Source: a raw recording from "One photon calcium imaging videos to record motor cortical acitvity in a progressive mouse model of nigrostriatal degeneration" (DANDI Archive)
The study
The authors image activity in primary motor cortex (M1) repeatedly, at several ages, in freely moving MitoPark mice, which gradually lose nigrostriatal dopamine neurons, and in control mice, during a reach-to-grasp task.

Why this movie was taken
It is one of many recordings in the collection, not chosen for what it shows, and may be uneventful. It is from a control (non-parkinsonian) mouse, ncb1796, at the 18-week age point. Virally delivered CaMKII-GCaMP6f labels excitatory neurons, listed as layer 5 intratelencephalic (IT) cells, and brightens as calcium rises when a neuron fires. M1 is seen from the side through an implanted prism lens with a head-mounted one-photon microscope. Left: fluorescence with out-of-focus glow; any blood vessels look dark. Right: same field, local change from baseline (dF/F minus its local blur, which removes field-wide changes); active neurons appear as bright spots, but vessel edges can also show with motion or width changes. Recorded at 20 Hz, 7 raw frames averaged per frame (about 0.35 s), so fast events are blurred; a 59.45 s excerpt of a longer session. No motion or bleaching correction was applied here. Reach times and scale are not given; the picture may be rotated or mirrored.

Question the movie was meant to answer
Which M1 neurons are active during the session, when and where, in a control animal, for comparison with MitoPark mice?

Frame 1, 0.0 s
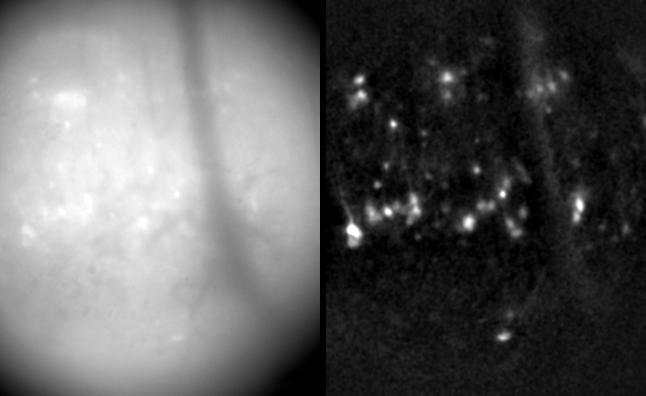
Excitatory neurons of a control mouse's primary motor cortex are being watched from the side, so the prism shows cortical depth along with lateral spread. Pyramidal cells here integrate sensory, thalamic and local cortical input. In other work, layer 5 IT cells project to other cortical areas and to striatum, and a subset fires consistently around a well-learned forelimb movement while others vary from session to session (PMC10601372). Spikes open voltage-gated calcium channels, and GCaMP6f brightens within tens of milliseconds but dims over hundreds or longer, so each signal reports recent firing rather than single spikes. The recording asks which cells fire, when and where, with dopamine input intact, as a reference for MitoPark mice.

The network is already active: a few dozen somata stand above baseline, many in a band across mid-depth, with scattered cells on one side and a lone pair on the other. The brightest cell, at the band's edge, also shows a thin process, probably its apical dendrite filled with calcium; its direction suggests the pial surface lies toward the scattered cells. Most other tissue is quiet. A large vessel crosses the layers, and its faint trace in the dF/F probably reflects motion or diameter change. Whether the mouse is reaching is unknown.

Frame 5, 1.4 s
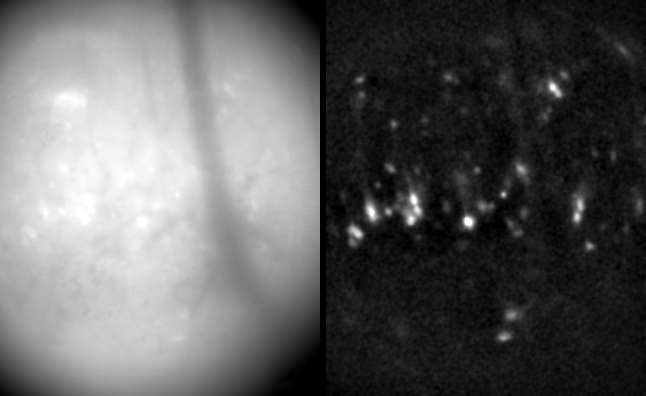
Firing is passing from one subset of pyramidal cells to another within about a second, with no population-wide burst. The scattered cells on the presumed pial side of the band mostly fade smoothly, as does the brightest cell at the band's edge, as expected when firing slows and calcium is pumped out while GCaMP6f unbinds. Meanwhile several band neurons brighten, a superficial cell across the vessel rises from about 0.7 s, and the dimmer member of the deep pair joins its neighbour.

Two more band cells fill thin processes at 0.7 to 1.0 s, nearly parallel to the first cell's, which strengthens the reading of apical dendrites pointing toward the pia. Back-propagating spikes probably carry the calcium there. The central cell's dendrite has mostly dimmed by 1.4 s while its soma stays bright; thin processes generally clear calcium faster. Neighbouring cells diverge, so shared movement is unlikely to explain the changes; different inputs or local inhibition could.

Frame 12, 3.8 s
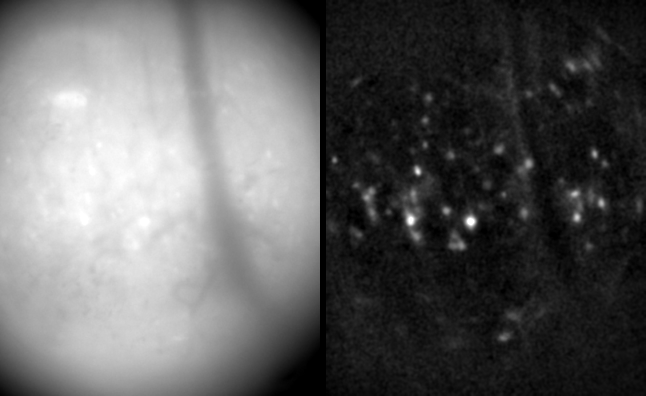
Activity is spreading out of the mid-depth band into a sparser, dimmer set of pyramidal cells on the presumed pial side. The strongest band cells away from the centre decline over about a second, as does the deep pair, probably as firing slows and calcium is cleared. The central cell stays bright throughout, so it is probably still spiking, since GCaMP6f would otherwise have dimmed by now.

Recruitment is staggered. A cell just deep to the central one appears by 1.7 s, peaks near 2.1 s and fades as an adjacent signal, probably another soma, joins it by 3.8 s. A superficial group across the vessel rises as its neighbour fades, then wanes too. A band cell re-brightens at 3.8 s, suggesting renewed firing.

The vessel's bright edge switches sides between 2.1 and 3.5 s, which favours tissue shift over dilation, possibly from the animal moving. The brightest somata outlast that reversal, so their signals are probably calcium; the faintest spots are less certain.

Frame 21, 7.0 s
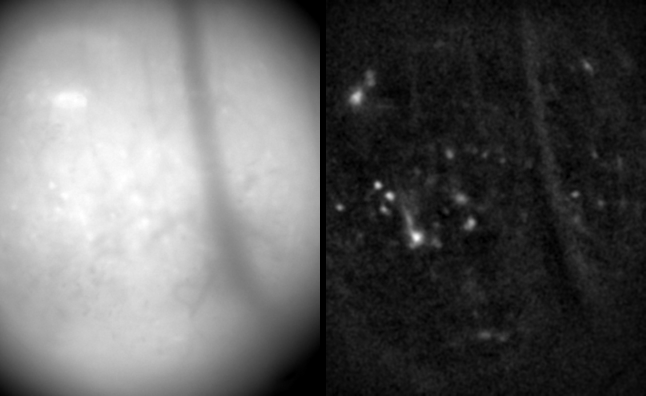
The active ensemble shrinks and changes members: broad, weak firing at about 4.2 s gives way to a few strongly active pyramidal cells on the side of the band away from the vessel. Cells across the vessel and most of the dim superficial set fade over one to two seconds, as expected when spiking slows and calcium is cleared. The central cell, which briefly lit its dendrite near 4.2 s, then dims steadily to a weak plateau by about 6.6 s, so its long bout is probably ending.

Recruitment stays staggered. Two neighbouring band cells are bright by 5.6 s, and a third joins by 6.3 s as one of them wanes. A nearby cell at the deep edge strengthens to 7.0 s and fills a thick process toward the presumed pia, again probably an apical dendrite. Far superficially, one cell appears by 5.6 s and a brighter neighbour by 7.0 s. Such turnover fits changing input or local inhibition.

Fine vessel traces appear and the large vessel's bright edge shifts, suggesting movement; selective soma changes are harder to explain that way.

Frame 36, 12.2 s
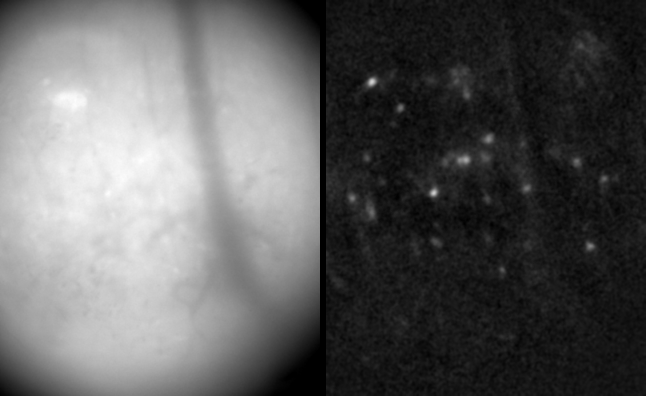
The band's activity moves through a local deep-edge cluster, thins to only a few cells by about 9.5 s, then gives way to a largely new, broader ensemble. The strong cell with the filled dendrite fades after 7.0 s, its process clearing before its soma. By 7.7 s, three tightly grouped neighbours beside it have switched on, and another cell just deep to them joins by 8.7 s. Such neighbours may share input. The cluster's brightest member takes about 1.8 s to halve, somewhat slower than most cells here; it may keep spiking at a falling rate, but slow calcium clearance could also explain it.

At 10.1 s the tissue jolts: the vessel shows strong paired edges and an embossed texture covers the field, probably because the mouse moved. Two far-superficial neurons are bright in that frame and remain so at 10.5 s, after the texture clears, so their signals are probably calcium. The brighter lies where the earlier pair's dimmer member was, suggesting the same cell fires again. They decline through 12.2 s as new somata appear more superficially in the band and across the vessel. Diffuse patches, including one at the band's margin from 9.8 s, are probably out-of-focus cells or neuropil. Any link between the movement and reaching remains unknown.

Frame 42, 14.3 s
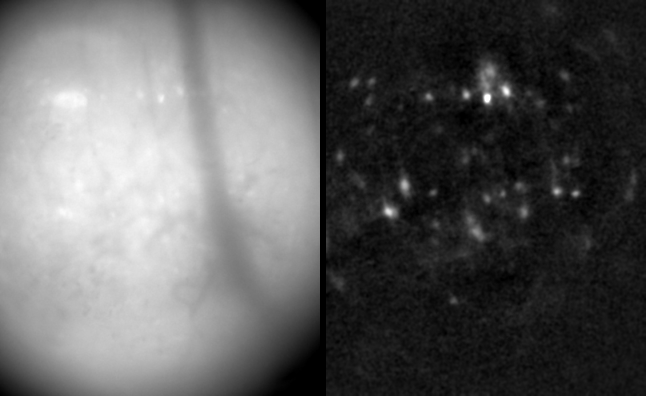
Firing shifts out of the mid-band ensemble into two new groups: a superficial row of neurons lying at similar depth, and cells along the deeper side of the band. One superficial cell turns on abruptly by 12.6 s, stays bright through 13.6 s, then wanes as two neighbours nearer the vessel rise at 14.0 s and brighten strongly by 14.3 s. Shared input to this sublayer could recruit them in sequence. Meanwhile the mid-band cells fade over one to two seconds, and two deeper neurons away from the vessel strengthen from 13.6 s.

A diffuse patch lies just superficial to the first cell before it peaks, and another grows with its neighbours. That pairing makes apical branches of these or nearby cells likelier than the out-of-focus somata I suggested earlier, and it supports the presumed pial direction. A cell beside the vessel lights by 13.3 s; its short process outlasts the vessel-edge signal of 13.6 s, so it is probably dendritic.

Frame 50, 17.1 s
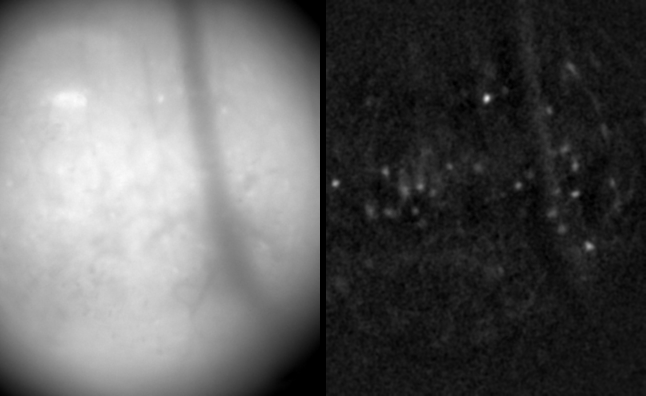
The broad ensemble collapses within about a second, leaving smaller groups that fire in turn. In the superficial row, the brightest neuron peaks near 14.7 s, and its neighbours fade by 15.4 s. It declines only slowly through 17.1 s, well beyond GCaMP6f's decay, so it is probably still spiking. The patch superficial to it dims with the neighbours rather than with this soma. It could be apical branches clearing faster than the cell body, or branches belonging to those neighbours.

In the band away from the vessel, the strong deep-edge cell fills a thin process toward the presumed pia at 14.7 s, then fades. A tight local cluster around it brightens together at 15.7 to 16.1 s and breaks up by 16.8 s, consistent with brief shared input. Activity then favours scattered cells beside and across the vessel, including a deeper one bright at 17.1 s. The vessel's long trace and fine lines beyond it suggest movement or a diameter change, so the faintest spots along its edge are uncertain.

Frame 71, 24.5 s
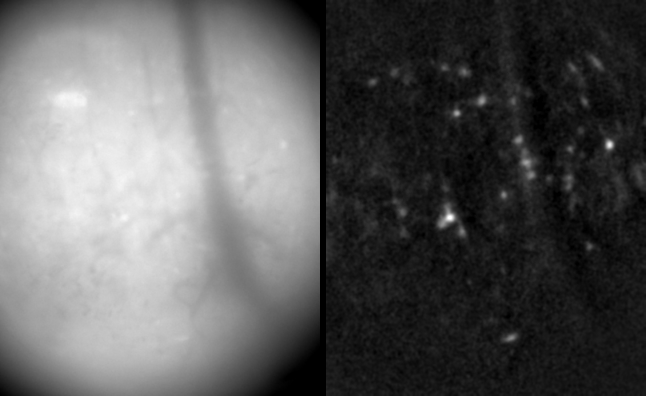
Activity thins from a broad ensemble on both sides of the vessel to a few cells by about 21.0 s, then rebuilds around different neurons. The earlier superficial cell fades by 19.6 s. Two neighbours at the band's deep edge outlast it; one is still bright at 22.0 s, so it probably spikes repeatedly.

At 19.6 s, paired edges on the vessel and embossed texture across the tissue show the clearest movement so far, probably from the mouse moving; a second jolt follows at 21.3 to 21.7 s. Several somata beside and away from the vessel stay in place at 21.0 s, so their signals are probably calcium.

A far-superficial neuron, at a site that signalled twice before, brightens during the second jolt and outlasts it. From 23.1 s other cells at similar depth join it, and by 23.4 s they form a superficial row that dims by 24.5 s; shared input to this sublayer could recruit them. Nearer the band's centre, tightly packed neighbours light up, with fine processes toward the presumed pia, again probably apical dendrites. These mostly clear by 24.5 s while one soma stays bright. A deep cell seen at 18.2 s signals again near 23.8 s, and cells beside and across the vessel become active, so individual neurons can rejoin later ensembles.

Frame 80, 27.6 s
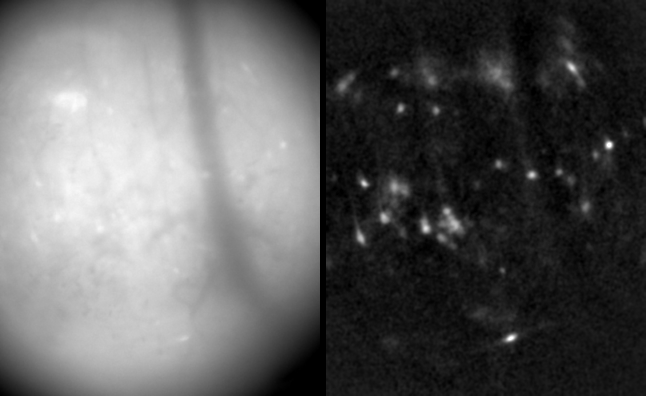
The network contracts to a small core of firing neurons, then recruits a broad ensemble across cortical depth within about a second. Superficial cells mostly fade by 25.9 s, and the deep cell nearly disappears by 26.6 s. The central cluster, a soma beside the vessel and another across it stay bright, too long for GCaMP6f decay alone, so they probably keep spiking.

By 27.3 s, two superficial neurons, several band cells away from the vessel and the deep cell are active together. Shared input, or release from inhibition, could drive this. The vessel trace is weak, so movement explains it poorly. Diffuse patches grow near the presumed pia through 27.6 s, possibly apical tufts of the newly recruited deeper cells; out-of-focus somata remain possible.

The reactivated deep cell looks drawn out, with faint extensions on both sides roughly across the apical axis. Cells near the edge of the field are generally stretched parallel to that edge, so the lens probably accounts for much of this shape, and it is weak evidence for horizontal dendrites.

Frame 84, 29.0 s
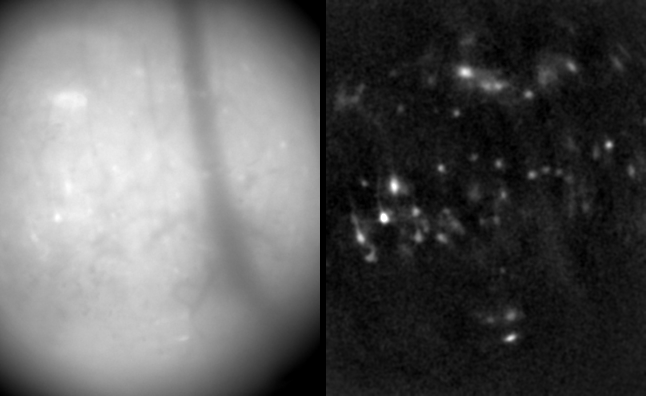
The broad ensemble weakens and changes members within about a second, and strong firing concentrates in a few neurons while new ones join. Bright signal roughly halves between 28.0 and 28.7 s, but most cells stay faintly active and the total is rising again by 29.0 s. The central cluster fades steadily, as expected when spiking slows and calcium is cleared. Two band cells farther from the vessel strengthen instead; the deeper one jumps at 29.0 s and fills a thin process toward the presumed pia, so its apical dendrite is probably carrying back-propagating spikes. Opposite trends in nearby cells fit changing input or local inhibition.

The deep neuron stays bright, and two neighbours just superficial to it become distinct by 28.7 s, extending recruitment to this depth.

Near the presumed pia, one diffuse patch peaks beside the vessel at 28.3 s as others wane, with no matching rise in deeper somata. This weakens my suggestion that these patches are tufts of the recruited deeper cells. At 29.0 s a compact superficial signal, probably a soma, brightens sharply with an adjoining patch, so local dendrites or out-of-focus cells are at least as likely.

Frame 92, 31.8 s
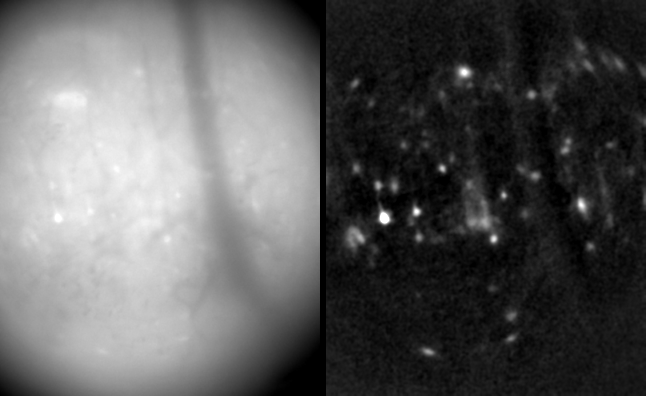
The network surges to one of its strongest states at 29.7 to 30.1 s, then declines over a second before a partly new ensemble joins. At the surge, cells fire together at all depths: the compact superficial soma, a small far-superficial group away from the vessel, band cells whose thin processes point toward the presumed pia, and at least two deep neurons. Shared excitation or disinhibition could drive this, since the vessel trace is weak. Bright signal falls to about a third by 31.1 s, although many cells remain faintly active.

The deep-edge cell with the filled process stays bright throughout, far longer than GCaMP6f decay allows, so it is probably spiking repeatedly. Its neighbour toward the presumed pia fades. In a closely stacked pair nearby, the deeper member dominates from 30.1 to 30.8 s and the shallower by 31.8 s; this reversal suggests two somata rather than one cell and its dendrite. The compact superficial soma outlasts its adjoining patch, consistent with dendrites clearing faster, or with separate out-of-focus cells.

From 31.5 s, a diffuse column with parallel strands grows toward the presumed pia, beside a newly active soma. It is probably a bundle of apical dendrites or an out-of-focus pyramidal cell. A new deep neuron peaks near 31.5 s, and a cell across the vessel strengthens. Vessel shading at 31.8 s suggests some movement, so faint streaks near it are uncertain.

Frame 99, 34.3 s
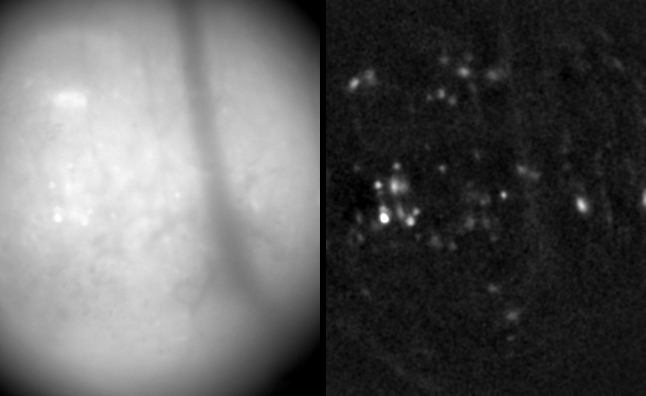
The broad ensemble peaks around 32.2 s and then contracts, leaving firing concentrated in a local cluster at the band's deep edge. Across the vessel, a strong soma and a separate elongated process brighten together. The process fades by 33.6 s while the soma stays active, so the process may be a dendrite of another cell. A superficial pair turns on by 32.2 s and wanes over one to two seconds, as expected when brief firing stops.

The diffuse column resolves into compact spots at its deep end with strands running toward the presumed pia. The strands clear by 33.6 s while faint basal spots remain, which favours several somata with bundled apical dendrites over one out-of-focus cell.

The persistent deep-edge cell stays bright, probably still spiking. From 32.9 s, close neighbours join it, and by 34.3 s one outshines the cell beside it; shared local input could recruit them. Vessel-edge signals at 33.6 to 33.9 s suggest movement, but the ensemble's decline had already begun.

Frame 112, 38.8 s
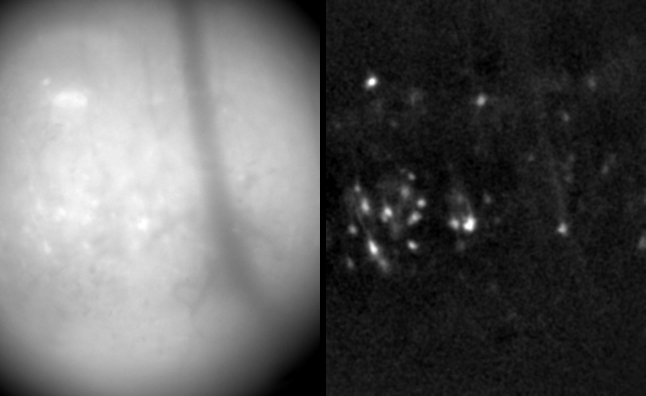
The network falls to one of its quietest states by about 36.4 s, then rebuilds around a largely different ensemble at the band's deep edge. Superficial, deep and cross-vessel cells fade first. The persistent deep-edge neuron dims over about two seconds, longer than GCaMP6f decay alone, so its spiking probably tapers rather than stopping abruptly.

By 37.4 s, several nearby cells are strongly active. A superficial neuron rises with them, peaks near 38.1 s and stays bright. Recruitment then spreads: one soma closer to the vessel lights by 38.1 s, and by 38.8 s it has a brighter neighbour, with thin processes toward the presumed pia. A dense local cluster is now active too, visible even in raw fluorescence, and one deep soma joins a long oblique process, probably its apical dendrite. Shared excitation or local disinhibition could drive this focal recruitment, while deeper cells remain quiet. Vessel traces at 35.7 and 37.4 s suggest movement, but not such selective brightening. A thin line above a soma beside the vessel could be dendrite or vessel edge.

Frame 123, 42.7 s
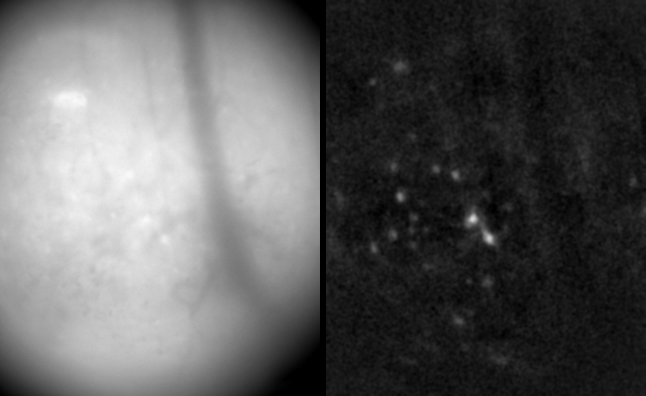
The dense ensemble at the band's deep edge peaks near 39.2 s and then winds down together over about two seconds. So many neighbours declining in parallel suggests that a shared excitatory drive is ebbing or that inhibition is growing. These signals take roughly one to two and a half seconds to halve, only somewhat slower than most transients here, so calcium clearance after firing stops could account for much of the fade, with or without tapering spikes. From 39.2 to 39.5 s, the cell with the long oblique process also lights shorter branches around its soma. The long process fades before the cell body, consistent with dendritic calcium clearing faster. Brief activity across the vessel and the strong superficial cell also wane.

Paired light and dark edges on the vessel at 41.3 s point to tissue movement, but most of the decline precedes them. A mid-band soma then brightens alone by 42.0 s. By 42.7 s, two cells nearer the vessel fire strongly, joined by a thin process that is probably the deeper cell's dendrite passing its neighbour. The shallower one lies at the edge of the earlier bright cluster, so it may be a stacked neighbour or the same cell reactivating. Faint spots appear deeper, possibly weakly active neurons.

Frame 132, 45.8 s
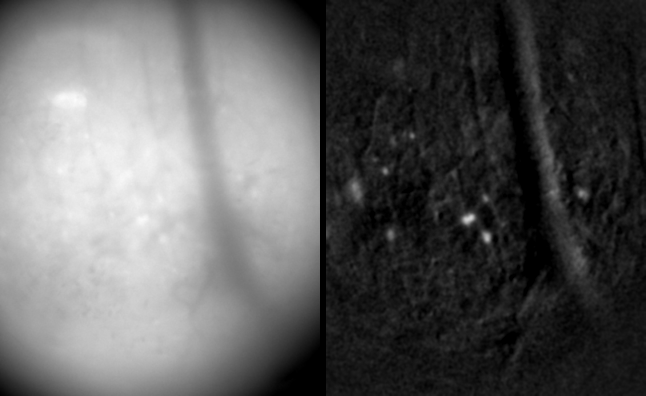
A small core of pyramidal cells beside the vessel keeps firing while recruitment spreads to scattered neurons, then partly ebbs. The core pair strengthens by 43.4 s as the faint deeper spots fade. A cell across the vessel rises from 43.4 s and peaks near 44.1 s, when a band cell away from the vessel also brightens strongly. Different inputs probably reach these separate cells.

By 44.8 s, the pair's shallower member has become two-lobed, and a thin process runs from it toward the presumed pia. The deeper member stays compact, so movement blur is unlikely; a tightly packed second soma has probably joined, which favours the stacked neighbours I raised earlier. The process linking the pair fades while the deeper soma stays bright, as expected if dendritic calcium clears faster.

The vessel's paired edges reverse sides between 43.4 and 45.5 s, and texture covers the tissue by 45.8 s, indicating movement, probably of the animal. The core somata persist through it, so their signals are probably calcium; the new fine lines are unreliable, and part of the dimming could be displacement.

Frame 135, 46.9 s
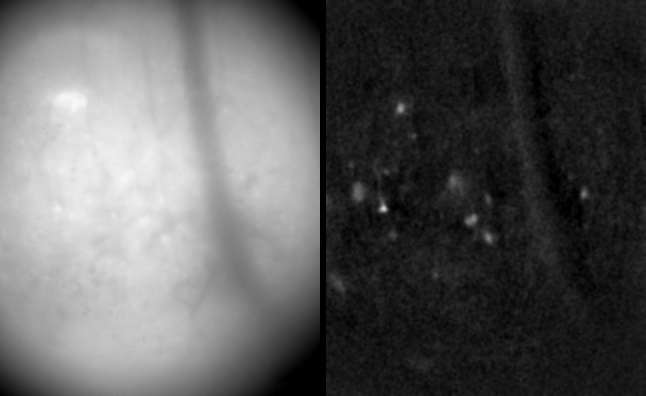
The core of firing neurons beside the vessel is winding down while new cells take over farther from the vessel. The two-lobed signal and its deeper neighbour dim gradually in place through 46.9 s. The movement texture has largely gone by 46.5 s, so this decline is probably falling calcium as spiking slows, not displacement. The two lobes also outlast the movement, which supports two packed somata.

In the band away from the vessel, a neuron barely visible at 46.2 s strengthens by 46.5 s. By 46.9 s it shows a sharp, tapered soma and a thin process toward the presumed pia, the form expected of a pyramidal cell whose apical dendrite fills with calcium, probably from back-propagating spikes. Its neighbour at the far edge fades meanwhile, so the pair probably receives different drive or inhibition.

A superficial neuron also rises from 46.5 s. A diffuse patch superficial to the core grows as the core dims, so an out-of-focus cell is likelier than the core's own dendrites. A weak vessel-edge reversal at 46.9 s suggests slight residual shift.

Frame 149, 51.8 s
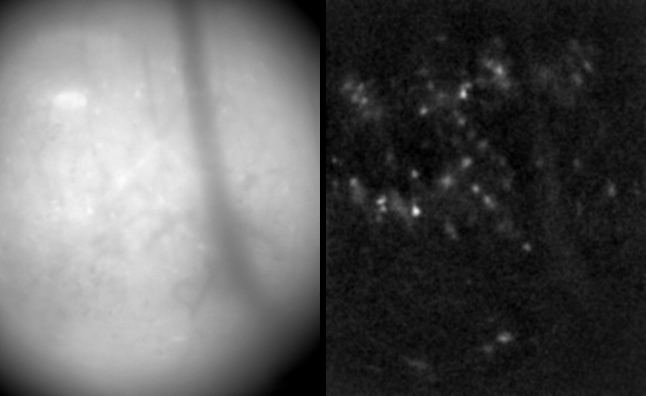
The network first narrows to one strong neuron, then recruits in two steps toward a broad ensemble weighted toward the presumed pia. As the core beside the vessel dims, a central deep-edge cell rises by 47.6 s, peaks near 48.3 to 48.6 s with a short, probably apical, process, and fades to half in about 1.2 s, as most cells here do when firing stops. The diffuse patch superficial to the core sharpens into a compact spot by 47.6 s, supporting a separate soma.

A first, modest wave builds from 50.0 to 50.7 s, with a deep cell and superficial cells on both sides of the vessel. The tapered neuron, nearly silent at 48.6 s, signals again by 50.7 s. This wave partly ebbs by 51.4 s before a stronger one begins: by 51.8 s, two packed spots lie at the tapered neuron's site, a neighbour brightens strongly, and superficial clusters rise on both sides of the vessel. Shared excitation or disinhibition could drive this, since weak vessel traces make movement an unlikely cause. Spots aligned along a faint oblique line in raw fluorescence at 51.8 s may be a beaded process rather than separate cells.

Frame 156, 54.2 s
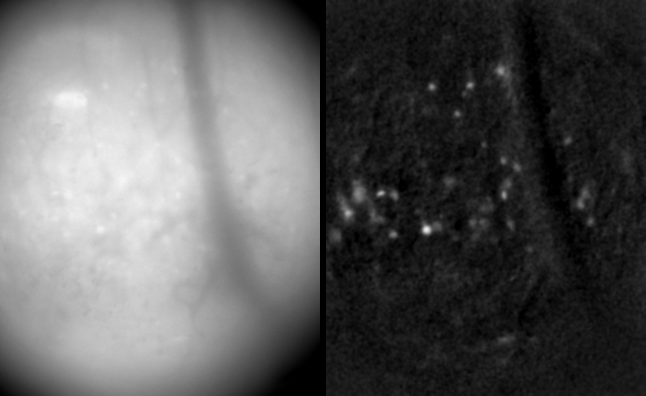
The broad ensemble reaches its peak, then drops to a smaller set of cells that wind down gradually. By 52.1 to 52.5 s, pyramidal cells crowd the band from its far margin to the vessel while a superficial group fires too, as shared excitation or disinhibition could produce. A neuron across the vessel flashes strongly at 52.5 s with a thin process toward the presumed pia, probably its apical dendrite; the process clears by 53.2 s.

Diffuse signals near the pia mostly clear by 53.2 s, but the compact superficial somata fade in place through 54.2 s, halving in about 1.0 to 1.6 s. That is ordinary for cells here, so it fits calcium clearing after firing stops and need not mean continued spiking. At the band's deep edge, one neuron switches on by 53.9 s against this decline. The two spots on the oblique line diverge, the shallower fading first, so the deeper is probably a soma rather than part of a beaded process.

A strong vessel trace from 53.2 s suggests movement or a diameter change, but the somata hardly shift.

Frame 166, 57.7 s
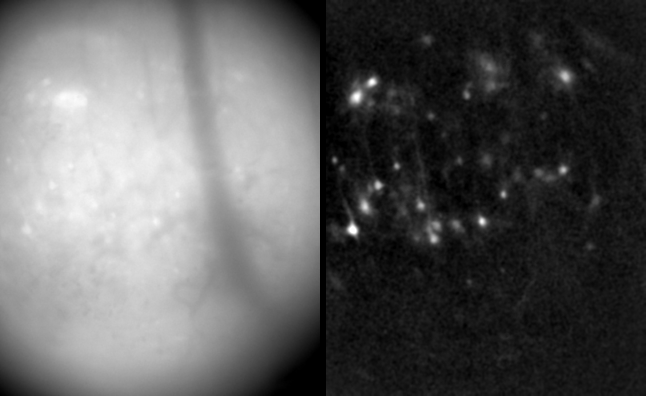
The network sinks to its quietest state of the recording at about 55.6 s, shifts among a few cells, then recruits a strong ensemble across depth within about 0.7 s. The previous group fades through 55.3 s after the vessel trace has largely gone, so falling calcium explains this better than movement. By 56.0 s, a superficial neuron with a dimmer adjoining spot turns on; it stays bright through 57.0 s, probably by continued spiking, then wanes as others join.

At 57.7 s, band cells away from the vessel brighten sharply, some even in raw fluorescence, with one deep-edge cell filling a thick process, probably its apical dendrite. A far-superficial pair and cells across the vessel join them. Shared excitation or disinhibition could drive this, since the vessel trace is weak.

A thin strand rising from a deep-edge pair lights briefly at 56.0 to 56.3 s and falls back by 56.7 s while the pair stays active, as expected of a thin dendrite. At 57.7 s it lights again and extends toward a diffuse superficial patch, with another strand roughly parallel. This partly revives apical branches as the source of such patches, though out-of-focus cells remain possible.

